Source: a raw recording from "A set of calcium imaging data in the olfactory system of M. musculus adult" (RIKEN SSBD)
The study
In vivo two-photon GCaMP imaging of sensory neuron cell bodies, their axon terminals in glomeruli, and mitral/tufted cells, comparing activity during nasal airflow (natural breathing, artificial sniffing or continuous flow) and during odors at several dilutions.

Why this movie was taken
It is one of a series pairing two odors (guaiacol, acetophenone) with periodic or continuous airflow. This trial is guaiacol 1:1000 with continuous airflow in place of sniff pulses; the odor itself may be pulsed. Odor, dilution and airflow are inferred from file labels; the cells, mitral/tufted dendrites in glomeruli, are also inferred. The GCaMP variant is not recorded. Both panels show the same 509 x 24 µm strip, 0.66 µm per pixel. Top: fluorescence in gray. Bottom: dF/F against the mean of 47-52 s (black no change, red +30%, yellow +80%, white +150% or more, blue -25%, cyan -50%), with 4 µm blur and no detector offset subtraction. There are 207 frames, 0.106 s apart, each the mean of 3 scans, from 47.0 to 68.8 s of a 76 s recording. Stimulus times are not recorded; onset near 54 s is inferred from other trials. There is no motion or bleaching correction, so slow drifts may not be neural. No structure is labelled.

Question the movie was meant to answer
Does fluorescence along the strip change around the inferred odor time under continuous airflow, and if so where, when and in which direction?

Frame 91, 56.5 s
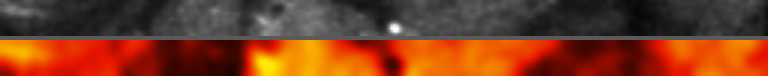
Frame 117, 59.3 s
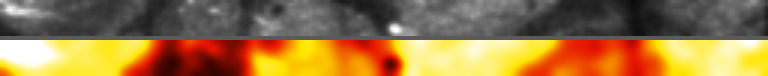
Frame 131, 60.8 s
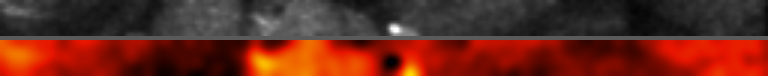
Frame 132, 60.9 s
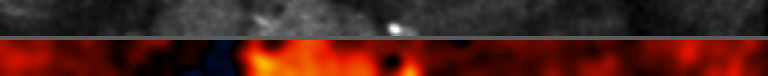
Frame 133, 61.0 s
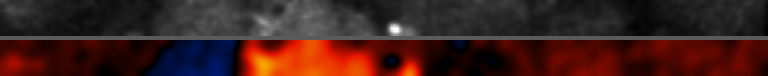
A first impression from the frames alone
One glomerulus ramps up over several odor bursts, then holds a flat after-odor plateau before falling. Seen: the tufts climb over about 1.5 s to 50-70% while neighbours burst within 0.1-0.2 s. When the fast tufts empty near 60.7-61.0 s, this glomerulus loses only about a third of its signal. It then stays nearly flat at 33-40% to about 62.2 s, drops noticeably between 63.2 and 63.9 s, and nears baseline by 66.3 s. Inference: plateau-then-fall is not the shape of simple exponential calcium clearance. It suggests two components, a part locked to the odor pulses and a self-sustaining or lingering-input part. The notes report that acetophenone drives these same tufts with fast decay, so the persistence seems to depend on the odor and not on the indicator. Candidates are guaiacol lingering on high-affinity receptors and long-lasting tufted-to-mitral excitation.

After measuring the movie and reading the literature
One odor lingers where another switches off quickly
In one spot of the mouse smell center, guaiacol built up a signal that faded in a slow, nearly straight decline over about six seconds after most of its neighbours had switched off, in three of three trials, although in three of three trials with another odor the same spot fell quickly.

What could not be tested comes first: these files hold no sensory-terminal imaging for this glomerulus, no odor trace and no drug trial, so the cause of the slow tail is open. The two odors also differ in dilution.

Each glomerulus of the olfactory bulb is fed by sensory neurons carrying one receptor type. In this strip guaiacol drives several glomeruli in ten crisp bursts, 0.6 s apart, and the fast tufts vanish with a time constant of about 0.2 s when the odor ends. One glomerulus behaves differently. It climbs over about 1.7 s, sags, and then declines for about six seconds. This happens in three of three guaiacol trials and none of three acetophenone trials.

The first reader was right about the slow climb and long persistence. The flat plateau is not established: against a straight fall, the early shelf gives p=0.051, 0.71 and 0.061 in the three trials, so two lean toward it and one does not. An exponential to baseline is rejected, but a smooth logistic fits the mean as well as or better than any plateau curve. A small pulse-locked part exists in all three trials, delayed by 0.10-0.15 s relative to fast neighbours. So two parts are visible during the odor, but a self-sustaining source is not needed to explain the fall.

The strongest control is acetophenone. In the same tufts it gives large, early bursts that adapt and end in a fast fall and an undershoot. The tail is therefore not the indicator. Relative to the same neighbours, this glomerulus leads with acetophenone and lags with guaiacol, three of three each.

I lean to a nasal origin, retained guaiacol or a product of it (about 50%), over a bulb circuit (about 30%) or altered inhibition (about 12%). The tails overlie in absolute brightness under continuous and periodic airflow. Evidence I first thought helpful did not hold: this glomerulus loses its sniff ripple after guaiacol (16% kept), but the right-hand glomerulus loses nearly as much (22% kept) without a tail, and acetophenone removes it too (5% kept). A one-ligand receptor model also fitted poorly constrained, unphysical values.

Prolonged and slowly building glomerular input that differs by odor in the same glomerulus is published (PMC8059884). A preprint links late, weakly modulated input to nasal metabolism (PMC13684750), on much shorter timescales. This is a clean new example of a known kind, in one glomerulus. The source paper could not be read. Terminals that switch off promptly after guaiacol would refute my reading and support the circuit.

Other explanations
1. Bulb circuit holding activity (tufted-to-mitral excitation, mGluR, or intrinsic prolonged depolarization), about 30%. FOR: PMC6597857 reports mitral responses outlasting any sensory input; MID shows a smaller tail in 3 of 3 guaiacol trials. AGAINST: the same tufts shut off quickly after acetophenone, so the holding would be odor- or dose-dependent. Not excluded.
2. Different inhibition: acetophenone leaves a deep suppression (-0.49 to -0.59 in SLOWmain just after offset) that could cut short a tail which guaiacol leaves uncovered, or guaiacol releases lateral inhibition; about 12%. Not excluded.
3. Slow indicator or calcium clearance, under 3%: contradicted by acetophenone in the same tufts.
4. Motion, focus, scatter, bleaching or processing, under 5%. The bright body shifts about 0.6-1.2 pixels (0.4-0.8 um) in y at the odor in all three guaiacol trials and does not recover as the tail fades; FAST and G1 show no tail; residuals correlate within the glomerulus (0.73-0.89) and not consistently outside (-0.57 to 0.29).
5. One linear leaky integration: rise tau 1.0 s, fall 2.5 s, joint rmse 0.154. Rejected as a complete account.
6. Residual vapor in the delivery line: possible only if sensed mainly by this receptor, because FAST, far-left, L2 and RIGHT clear at once.

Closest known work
Nearest: PMC8059884 (opened). Glutamate input to mouse mitral/tufted dendrites shows 'prolonged increases that returned slowly to baseline after odorant offset' and slow facilitating rises; patterns differ for the same glomerulus with different odorants; sniff modulation falls with concentration, with sorption or clearance suggested. Same kind of phenomenon. Left as new here: one guaiacol/acetophenone contrast with the straight fall and the reversal of pulse timing, in one glomerulus.
PMC13684750 (preprint, opened): nasal metabolites drive delayed, weakly modulated, accumulating glomerular responses, including in mitral/tufted cells. Differs: esters and acids; delays near 0.1 s and mucus decay about 0.2 s, far shorter than this tail; guaiacol not found in the text search.
PMC8578712 (opened): diverse temporal patterns of glutamatergic drive persist after glutamate-receptor block, favouring input over circuit.
PMC13066794 (opened): post-odor activity lasts many seconds in mouse glomeruli, mainly as inverted OFF responses; resembles the acetophenone undershoot, not this excitatory tail.
PMC6597857 (opened): mitral responses outlasting sensory input; supports the circuit rival.
PMC5579037 (abstract only): CYP1a2 alters receptor responses to acetophenone in heterologous cells.
PMC13116878 (opened): airflow-driven basal glomerular activity.

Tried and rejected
Plateau-plus-exponential, line, free-floor exponential and logistic fits, per trial and on the mean, and a block-bootstrap slope test: plateau not established. Linear leaky integrator: rejected. One-ligand Hill model driven by the fast tufts: unphysical parameters, not used as support. Zero-lag regression on FAST suggested no pulse-locked part in 125; allowing a lag showed a small delayed one. Ripple loss as a sign of lingering odor: rejected after checking all seven glomerular regions. Smaller dF/F in periodic trial 128 is largely a higher airflow-driven baseline. Data handling: frames are means of 3 scans at 0.106 s and only 47.0-68.8 s is given; neither averaging nor excerpting can create a 6 s tail limited to some regions, but the excerpt hides the final baseline, which weakens floor and curve-shape fits. Saturated pixels in the region are at most 0.00003 and no pixels sit at the display floor in the two movies checked, 124 and 128. The 0.15 s lags are near 1.5 frames and come from phase fits over seven cycles.

